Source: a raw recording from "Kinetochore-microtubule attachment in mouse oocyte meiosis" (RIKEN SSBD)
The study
The authors image live mouse oocytes to ask how the stability of kinetochore-microtubule attachments is controlled during meiosis I, and how it relates to stretching of the bivalents (paired homologous chromosomes) and to kinases and phosphatases at kinetochores.

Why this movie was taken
It is one of several raw recordings following kinetochores over time; the folder name says the first 5 h of meiosis I, but the stage at the first frame is not recorded. The oocyte expresses Hec1-mEGFP (green, outer kinetochore) and tdTomato-CENP-C (magenta, inner kinetochore). "Nuf" in the file name is unexplained; it may mean co-expressed Nuf2. No drug treatment is stated. Left: confocal fluorescence, maximum projection of 17 planes 1.5 µm apart, so depth is lost and spots may overlap. Right: transmitted light, middle plane only. 16 frames, about 19.5 min apart, 0 to 292.2 min; two are missing and black. Field 27 µm, 0.060 µm per pixel. Whole-field jumps are probably re-centring. Images are smoothed, gamma 0.8, with fixed contrast per channel; bleaching is uncorrected, so brightness needs caution. The long interval hides fast movements.
Question the movie was meant to answer (inferred): where are the two kinetochore markers, and do their arrangement and relative positions change over these hours?

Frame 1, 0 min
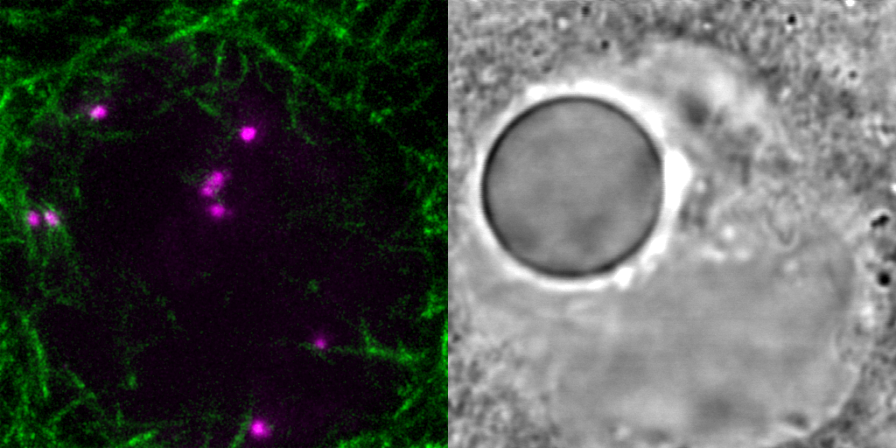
The oocyte is still in prophase of meiosis I with its nuclear barrier intact: a round nucleolus about 11 µm across sits inside a large, pale nuclear region, and a faint CENP-C haze fills that region and stops at its edge. Breakdown of the envelope may be close, but nothing here times it. A mouse oocyte carries 20 bivalents, homologous pairs held together by crossovers, with sister kinetochores acting largely as one unit. CENP-C marks the inner kinetochore on centromeric chromatin; Hec1, in the Ndc80 complex with Nuf2, is the outer part that grips microtubules. As a bipolar spindle assembles without centrosomes, homologous kinetochores must attach to opposite poles and stretch the bivalent. In other work, stable attachments form slowly, over hours, and the recording asks how both layers behave meanwhile.

For now, CENP-C forms only a few compact spots, several along the nucleolar rim, so these are probably centromeres clustered in chromocentres. Hec1 is largely excluded from the nuclear interior and decorates cytoplasmic filaments, most likely microtubules bound by excess Hec1, perhaps with co-expressed Nuf2. Some filaments appear to reach inward, although projection could place overlying ones there. Hec1 overlaps CENP-C most clearly at the peripheral spots nearest the filaments and weakly in the central group. In other mouse oocytes most Hec1 stays outside the nucleus and joins inner kinetochore proteins only after breakdown (PMC3659288), so this overlap may be filaments lying over the nuclear edge rather than early loading. No spindle exists yet.

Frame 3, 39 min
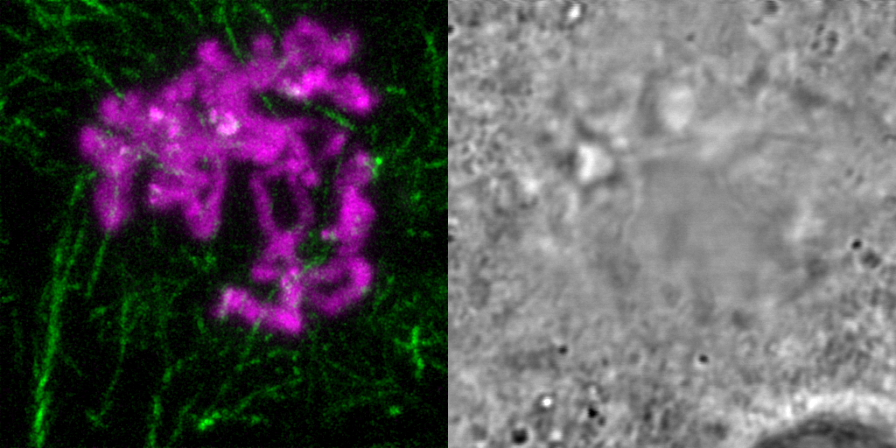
The oocyte has now broken down its nuclear envelope and entered meiosis I, exposing its chromosomes to cytoplasmic microtubules. The nucleus stayed pale, kept its nucleolus and still confined the faint CENP-C haze at 19 min, so breakdown fell within the next interval. By 39 min the nucleolus and smooth nucleoplasm are gone, presumably because rising Cdk1 activity disassembled the lamina and nucleolus and drove chromosome condensation.

CENP-C now coats whole chromosomes instead of a few centromeric spots. Probably the excess protein, some of it faintly diffuse in the nucleus before, has bound the condensing arms. It therefore outlines rods and loops; the loops may be ring-shaped bivalents with two crossovers, though overlap in projection could mimic them.

Hec1 brightens in patches on the chromosomes, consistent with early kinetochore loading, and its filaments now run alongside and between them. The chromosomes form an irregular, unaligned mass, with no bipolar spindle evident.

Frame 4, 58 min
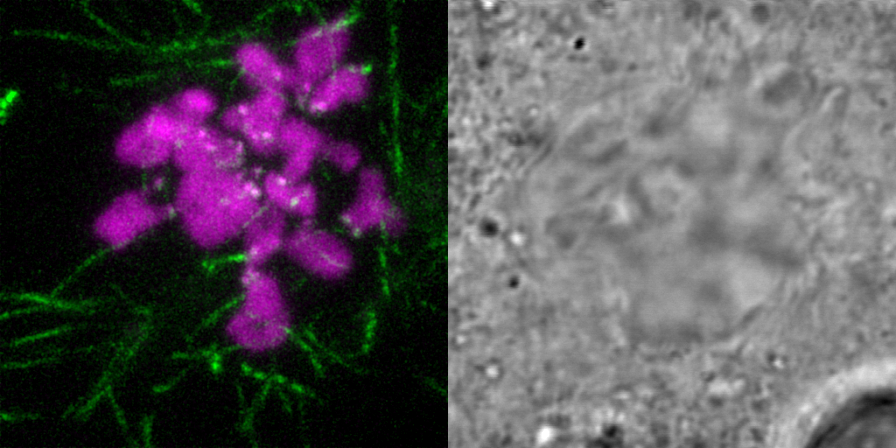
The bivalents have condensed strongly and begun to organise around their kinetochores. The thin rods and loops of 39 min are now short, thick, smooth-edged bodies, several separated by clear gaps, as expected from condensin-driven compaction under high Cdk1 activity. CENP-C still coats the whole chromosome, so it reports chromosome shape as much as the inner kinetochore.

Hec1 has resolved from diffuse patches into small discrete spots, some paired and overlapping local CENP-C peaks, so outer kinetochores are probably assembling at defined centromeres. Many of these spots face the middle of the group: the outlying chromosomes narrow to a Hec1-bearing tip pointing inward, with their bulk outward. Mouse centromeres lie near chromosome ends, so early microtubules in the centre may be drawing centromeres in while arms are pushed out, although projection could exaggerate this.

Most Hec1-decorated filaments still surround the chromosomes, with a few short ones among them. No poles or aligned bivalents are evident, so stable end-on attachment cannot be inferred.

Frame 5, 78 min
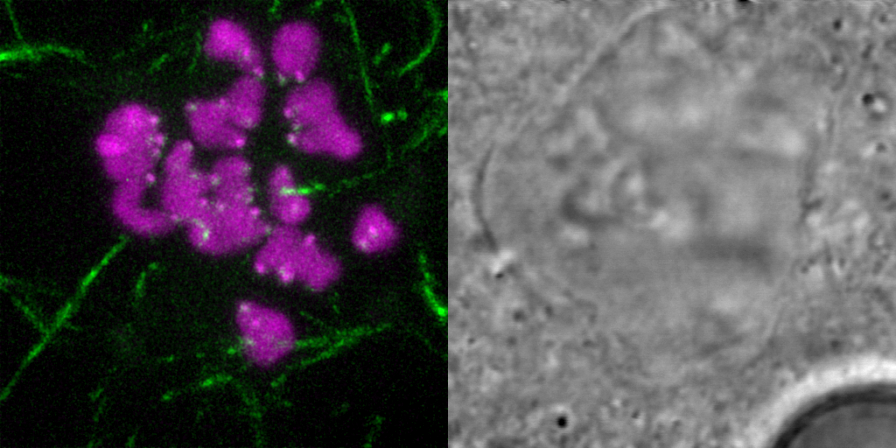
The bivalents are now individualising, and their kinetochores are maturing into compact, separate structures. The dense central mass of 58 min has opened into distinct clumps with wider gaps, although the group still spans about 20 µm; with fewer than 20 bodies resolved, many bivalents must still overlap.

CENP-C remains on the arms, but more of its local peaks now stand out at chromosome edges and tips, and small Hec1 spots overlap or adjoin many of them. This fits continued outer kinetochore assembly. Most outlying chromosomes still turn these spots inward, which strengthens the earlier reading, though a lower one does not. In mouse oocytes, chromosomes travel over the surface of a spherical early spindle at this stage (PMC12457643). That could explain the open centre here, and a faint Hec1 haze now fills the gaps between chromosomes and fades outward over several micrometres. The haze may be weakly decorated microtubules of such a ball, or soluble Hec1 in cytoplasm cleared of granules.

Fewer Hec1 filaments flank the chromosomes. One ends over a small bivalent, perhaps a lateral contact or just projection overlap. With no poles or visible biorientation, stretching has probably not begun.

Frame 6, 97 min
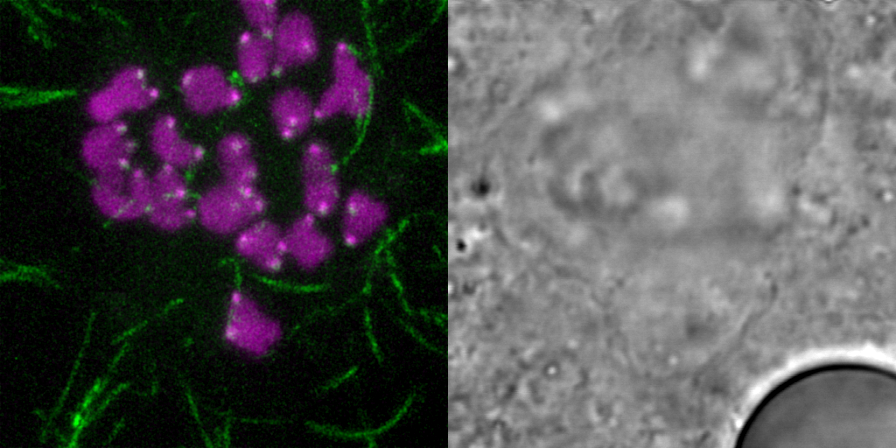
The bivalents have now separated enough to show individual kinetochore pairs. The large clumps of 78 min have resolved into roughly 16 to 18 bodies, close to the expected 20. CENP-C foci stand out more sharply from the arms, and most have Hec1 overlapping or beside them, consistent with continued outer kinetochore assembly and compaction of the centromeres.

Several bodies carry two such foci, probably homologous kinetochores. On some they lie at opposite ends or sides, including one elongated bivalent; on others they sit close together on one face. The pairs share no common axis, so the separated ones need not be under opposing pull: bivalent shape alone could place them apart. The inward-facing arrangement is also less uniform than before.

Short Hec1 strands and clumps now lie between chromosomes, some touching kinetochores, and a long filament skirts two bivalents. These may be early lateral contacts, though projection could create them. No bipolar spindle is evident.

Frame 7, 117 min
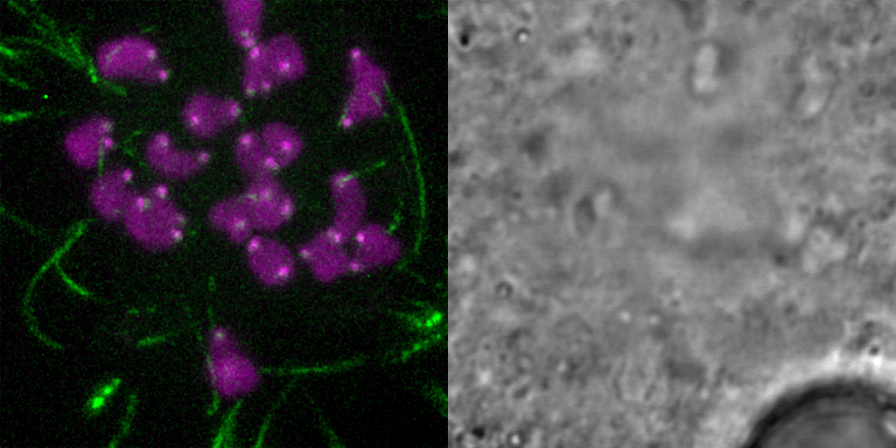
The bivalents continue to individualise, and the kinetochore pairs are now easier to read, but there is still no sign of sustained bipolar pulling. Several central bodies have pulled clear of their neighbours. A crescent-shaped bivalent carries a CENP-C focus with Hec1 at each tip, and two rounder ones carry foci at opposite ends, as expected for homologous kinetochores at chromosome ends. Pair spacing depends on bivalent shape: about 1.5-2.5 µm on compact and crescent-shaped ones, 3.5 µm on an elongated one and 4.2 µm across a triangular one. In the bivalents recognisable at 97 min it has stayed similar or fallen slightly, and the pairs still point in different directions, so shape explains the spacing without stretching.

The Hec1 clumps and strands between the central chromosomes have largely gone, so those contacts were probably transient, or their microtubules have lost Hec1. The Hec1 haze remains around the group. Outer filaments persist: one crosses a kinetochore-bearing tip on an outlying bivalent, perhaps a lateral contact. The most isolated bivalent lies farther from the group, flanked by filaments and its narrow tip still facing inward; what moved it is unclear. No spindle poles or alignment are visible.

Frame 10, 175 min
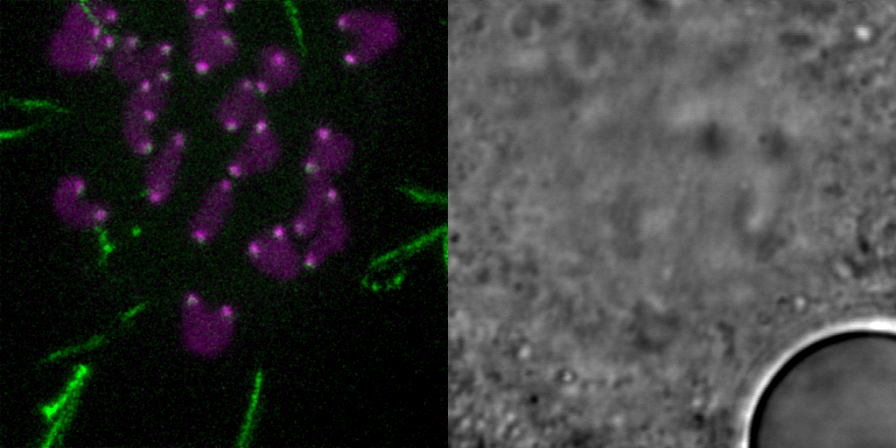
The bivalents have begun to respond to opposing pull, so microtubules have probably been sorted toward two poles in the unrecorded 58 minutes. Several central bivalents are now narrow and elongated, with a CENP-C focus and overlapping Hec1 at each end, and the clearest share one axis to within about 5°. Their kinetochore pairs lie about 3-3.7 µm apart, no more than the widest pairs before, so spacing alone proves little. The narrowing and the shared axis are new, and shape alone explains them poorly; homologous kinetochores pulled toward opposite poles while crossovers hold them together would. Attachment stability cannot be judged from one time point.

The response is uneven. Some outlying bivalents are bent or compact, with both kinetochores on the inward face about 2.2 µm apart, so they are probably not yet bioriented. No tight metaphase plate has formed.

CENP-C on the arms has lost about half its signal since 117 min while the foci lost about a sixth, which bleaching alone would not readily produce, so arm-bound protein has probably fallen. The Hec1 haze now forms a roundish, fairly well-bounded zone about 20 µm wide around the chromosomes, with the filaments outside it: probably the early spindle, not yet elongated. In other mouse oocytes, bipolar sorting also begins inside a spherical spindle (PMC12457643).

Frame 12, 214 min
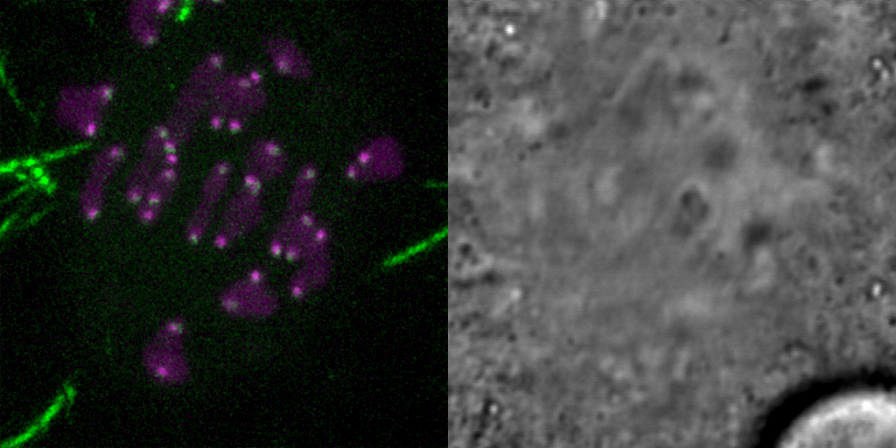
The bivalents are coming under more sustained bipolar tension, and the central ones are congressing into a loose, metaphase-like row. Several now lie side by side, narrow and nearly parallel, with their long axes roughly across the row. In the clearest, the CENP-C foci at the two ends are about 4-4.4 µm apart, against 3-3.7 µm at 175 min. This fits homologous kinetochores holding opposite-pole attachments more firmly while crossovers resist, although attachment stability itself is not measured.

Individual bivalents probably biorient at different times. A bent one at the edge of the group, if correctly followed, spread its kinetochores from about 2 to 3.5 µm by 195 min, then straightened at about 4 µm. Two bivalents now lie beyond the row. If the farther one is the isolated bivalent of 175 min, it no longer has both kinetochores on its inward face; one lies toward its far end, suggesting reorientation. Others remain compact with both facing inward.

Hec1 still overlaps CENP-C at these tips, with no offset resolved within this time point. Its haze zone is now slightly oval, its long axis matching that of the bivalents, as expected if it is a spindle beginning to elongate. Hec1 filaments remain outside it, fewer than before, and no discrete poles are visible.

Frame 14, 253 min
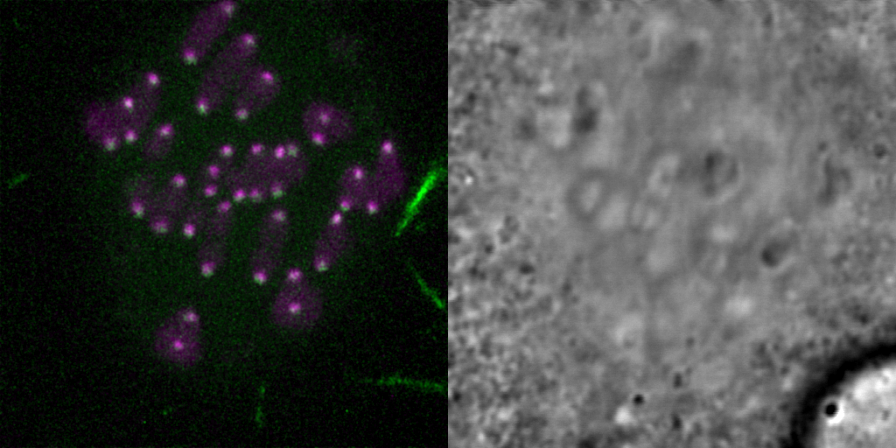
The oocyte now has most bivalents under opposite-pole pull, but they have not gathered into a tighter plate. The row of 214 min has spread into several tiers whose long axes still roughly agree, either because bivalents are shifting along the spindle or because the plate has tilted in projection. The longest pair of CENP-C foci is now about 4.9 µm apart and others about 3.7-4 µm, while several central pairs measure only 2.5-3 µm. Tilt or differing tension could explain that range.

One outlying bivalent, if correctly followed, moved its kinetochores from about 1.2 µm apart, both facing inward, to 3.6 µm by 234 min and 3.7 µm now, with its arms still bulging outward, so it has probably bioriented. The isolated bivalent, followed from 214 min, fell back from about 2.7 to 1.9 µm, so the reorientation suggested then did not become lasting stretch.

Hec1 stays with CENP-C at the tips. The Hec1 haze around the chromosomes, present for hours, now stands out more clearly within its granule-poor zone, while few bright filaments remain outside. That fits a growing share of Hec1 on or within the spindle, although outlying filaments may also have left the imaged field.

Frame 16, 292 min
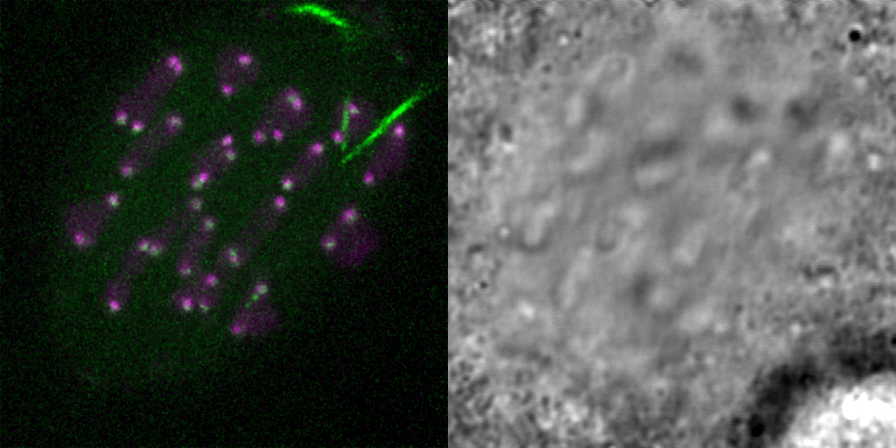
The spindle has become clearly elongated and imposes one axis on nearly all the bivalents, including most outlying ones, but they remain spread over several tiers rather than drawn into a tight plate. The Hec1 haze zone, only about 1.2 times longer than wide at 253 min, is now about 1.65 times, roughly 27 by 17 µm, and its long axis matches that of the stretched bivalents. This supports reading it as the spindle, about 4.3 h after envelope breakdown; in other work bipolar spindles form slowly, over 4-6 h, in mouse meiosis I (PMC7253481). The shared bivalent axis has turned relative to the field by only about 15°, so the spindle or whole oocyte has probably rotated a little, and a tilt toward the image plane could exaggerate the elongation.

Stretch appears maintained rather than growing: the clearest pairs of CENP-C foci lie about 4.1-4.5 µm apart, others 2-3.4 µm. The isolated bivalent, if correctly followed, has gone from about 1.9 to 2.4 to 2.8 µm, so its retreat at 253 min was temporary. A short, beaded Hec1 strand now lies between its kinetochores, yet its arms still bulge outward, leaving its attachment uncertain.

Some bivalent ends show two foci. About 39 foci are visible in all, close to the 40 expected if each homologue contributes one, so most doubled ends are probably overlapping bivalents rather than separated sister kinetochores. Hec1 stays at CENP-C without a resolved offset at this time point. No homologues have separated, so anaphase I has not begun.

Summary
Meiosis I must attach each pair of homologous kinetochores to opposite spindle poles while crossovers hold the bivalent together. The oocyte kept its nucleolus and nuclear barrier at 0 and 19 min and broke down its nuclear envelope by 39 min. Its bivalents then condensed into short bodies (58 min), with Hec1 gathering at discrete CENP-C foci, many facing the middle of the group. From 78 to 117 min they individualised, while a Hec1 haze, probably the early spindle, filled the space around them. At 97-117 min kinetochore pairs spanned about 1.5 to 4.3 µm according to bivalent shape, in no common direction. After the missing frames, at 175 min, central bivalents were narrow and shared an axis within a still roundish haze zone, probably because microtubules had been sorted toward two poles. Clear pairs reached about 4-4.4 µm at 214 min, and the longest 4.9 µm at 253 min, then 4.1-4.5 µm among the clearest at 292 min. Outlying bivalents lagged and some probably bioriented late. By 292 min the haze zone had become spindle-shaped, about 1.65 times longer than wide, and nearly all bivalents followed its axis but lay in several tiers. No tight plate and no anaphase I occurred.

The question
The movie answers this partly. Before breakdown, CENP-C marks a few probably clustered centromeres while Hec1 is mostly on cytoplasmic filaments (0 min). By 58 min Hec1 forms small chromosomal spots, and by 97-117 min it overlaps or adjoins most CENP-C foci. CENP-C also coats the arms, so it is not purely a kinetochore marker; that coat fades much faster than the foci, by about 80% against 20% from 58 to 292 min. The arrangement clearly changes: scattered pair orientations (117 min) become aligned, stretched pairs (175, 214 and 292 min). Hec1 and CENP-C look superimposed in single kinetochores. Averaged over about 50 pair measurements from 175 to 292 min, however, Hec1 lies about 40 nm farther out along the axis joining homologous kinetochores, with no sideways shift. This offset does not grow with bivalent stretch. Attachment stability, individual histories and the onset of stretching remain unresolved because of the 19.5 min interval and the missing frames.

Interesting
First, Hec1 filaments outside the spindle dwindle from a dense network at 39 min to a few bright ones at 253-292 min, while the spindle itself shows only haze. Excess Hec1 may bundle and stabilise some microtubules, or form filaments without them; the loss could be disassembly or capture by the spindle. That they are microtubules is likely but unproven, and the haze may include soluble Hec1. Test with a tubulin marker, cold treatment and lower expression.

Second, some outlying bivalents keep their arms bulging outward although their kinetochores have spread, and at 292 min a short Hec1 strand lies between one pair. In other mouse oocytes, kinetochores attached to both poles are commoner in the outer region of the spindle equator, where pull is thought weaker (PMC12457643). The strand could be a microtubule bundle holding both kinetochores laterally. Confidence is low, because projection could place it there. Faster three-dimensional imaging with tubulin, then cold fixation, would tell.

Third, the small outward offset of Hec1 is similar in compact and in well-stretched bivalents, so it may reflect the built-in layering of the kinetochore more than tension. Confidence is low to moderate: single pairs scatter by about 60 nm, the same bivalents recur, the 292 min average is near zero, and planes are 1.5 µm apart. Measure it in finely spaced planes, with and without microtubules.

